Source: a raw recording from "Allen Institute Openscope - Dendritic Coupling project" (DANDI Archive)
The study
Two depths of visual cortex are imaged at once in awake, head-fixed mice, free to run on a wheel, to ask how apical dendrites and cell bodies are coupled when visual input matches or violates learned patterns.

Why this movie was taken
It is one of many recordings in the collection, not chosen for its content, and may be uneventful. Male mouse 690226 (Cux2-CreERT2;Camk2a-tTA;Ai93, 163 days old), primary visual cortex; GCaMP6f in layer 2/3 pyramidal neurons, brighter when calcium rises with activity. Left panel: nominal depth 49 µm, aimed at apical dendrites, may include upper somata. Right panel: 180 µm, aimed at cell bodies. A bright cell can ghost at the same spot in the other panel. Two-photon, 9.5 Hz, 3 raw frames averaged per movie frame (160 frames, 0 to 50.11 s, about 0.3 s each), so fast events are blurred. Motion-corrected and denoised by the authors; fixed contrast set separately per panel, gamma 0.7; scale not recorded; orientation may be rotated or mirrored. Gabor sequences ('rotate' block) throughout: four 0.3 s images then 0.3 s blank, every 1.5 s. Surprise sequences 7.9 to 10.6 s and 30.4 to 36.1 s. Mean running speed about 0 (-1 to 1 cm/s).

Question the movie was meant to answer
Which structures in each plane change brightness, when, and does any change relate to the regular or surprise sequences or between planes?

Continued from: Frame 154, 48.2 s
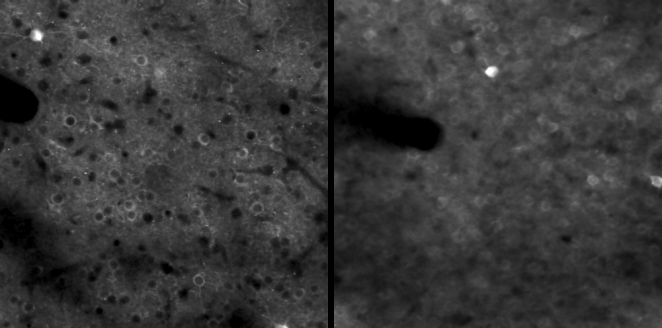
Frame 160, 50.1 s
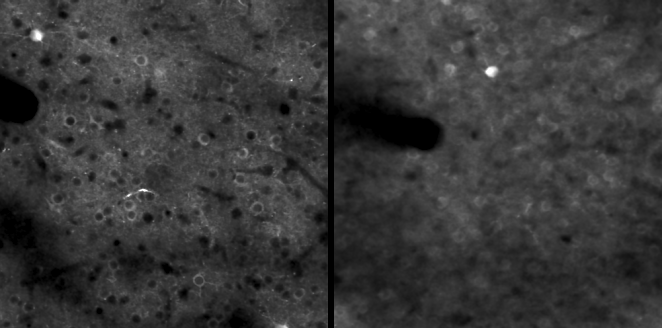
Deep firing ends, and activity shifts to thin shallow dendrites. The edge soma and its short process lose most of their calcium from 48.2 to 48.8 s; the neighbouring deep soma peaks at 48.5 s, then returns to a faint ring by 49.2 s, fitting brief bursts followed by clearance.

In the shallow plane, separate processes take turns: a short curved one is active at 48.8 to 49.2 s, one near the large vessel at 49.5 to 49.8 s, and the arched dendrite seen at 2.5, 12.6, 13.9 and 26.8 s lights up again along its visible length at 49.8 s and stays bright at 50.1 s. The ring-like somata beside the arch stay dim, and no deep soma brightens beneath it, so the calcium probably reflects local dendritic input or spikes from a cell out of plane.

At 50.1 s another deep soma brightens near the persistently bright one, as does a short deep process. If a regular sequence began near 49.9 s, the arch's onset straddles blank and first image. Its five onsets fall at different points in the sequence and all in regular cycles, so no stimulus trigger can be assigned and no surprise is needed.

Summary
Layer 2/3 pyramidal neurons combine feedforward drive near the soma with long-range input to apical tufts. GCaMP6f reports the calcium that spikes and dendritic events admit; in this mouse line single spikes often escape detection (PMC8060029). Activity was sparse and brief. Deep somata fired in changing small groups, for example at 2.8 to 3.2, 6.0, 10.7 to 11.0, 34.4 to 35.6 and 48.2 s. In several cells nearby processes brightened with the soma and faded sooner, consistent with back-propagating spikes and faster clearance from thin dendrites. New transients were commonest in the first 15 s, then fell to roughly half that rate or less in both planes.

The shallow plane also held somata. A ring-like cell, a lower neighbour and the soma with processes were co-active near 10.4, 12.9, 17.3 to 18.3 and 20.5 to 21.1 s. The lower cell then burst repeatedly until 46.0 s, and a lower-edge soma with long dendrites fired separately, most strongly at 2.2, 19.9, 24.3 and 27.4 s. One arched dendrite lit up five times, from 2.5 to 49.8 s, without a visible soma. With running near zero, little of this turnover can reflect locomotion.

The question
Partly answered. Somata with attached processes changed in both planes, and isolated dendrites in the shallow one. Some changes relate to the regular sequence. The shallow soma with processes began most of its rises 0.4 to 0.7 s after a presumed sequence start, around the second image, in 15 of about 33 cycles (timing-jitter test, p below 0.001). A few frequently active deep somata also clustered in phase, and the corner soma fired around the third image in four consecutive cycles, 8.5 to 13.2 s. Both planes' mean signals carried a small 1.5 s rhythm, as in the same mouse's Gabor clip a day later but not its natural-movie clip.

No relation to surprise is shown. Phase-locked cells fired in surprise and regular sequences alike, strong bursts in surprise blocks (8.5, 10.4, 34.0 s) mostly began before the presumed last image, and comparable bursts occurred without surprise. No dendrite was traced between planes. Several bright cells leave faint same-position copies in the other plane, so those matches are probably ghosts. Inferred sequence times, frame averaging and only six surprise sequences limit the test.

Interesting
First, the soma with processes and the lower cell tended to fire in the same sequences but at different phases, and did so again in the next day's clip. In a related design the mean orientation varies between sequences (PMC10860604), so shared orientation tuning could select the cycles; a common subnetwork or internal state could too. Confidence is moderate for co-activity, low for cause. Trial-by-trial orientations and full-rate traces would test this.

Second, the soma with processes lost most of its signal, from bright early to a dim outline after about 30 s, while the lower cell kept bursting. Nearby rings kept their brightness to within about 7% and the tissue pattern stayed stable after about 12 s, so a focal shift is unlikely. It was active again the next day. Adaptation or a change of state could explain the decline; pupil tracking and longer recordings would help.

Third, one deep soma and one shallow soma stay bright throughout, the deep one without a visible dark nucleus, and both are again steadily bright the next day. Nuclear filling accompanies GCaMP side effects and weaker responses (PMC9699699); high expression or a non-neuronal source therefore seems likelier than sustained firing, though display saturation could hide small changes. Raw traces, a structural marker and cell-attached recording would distinguish these.

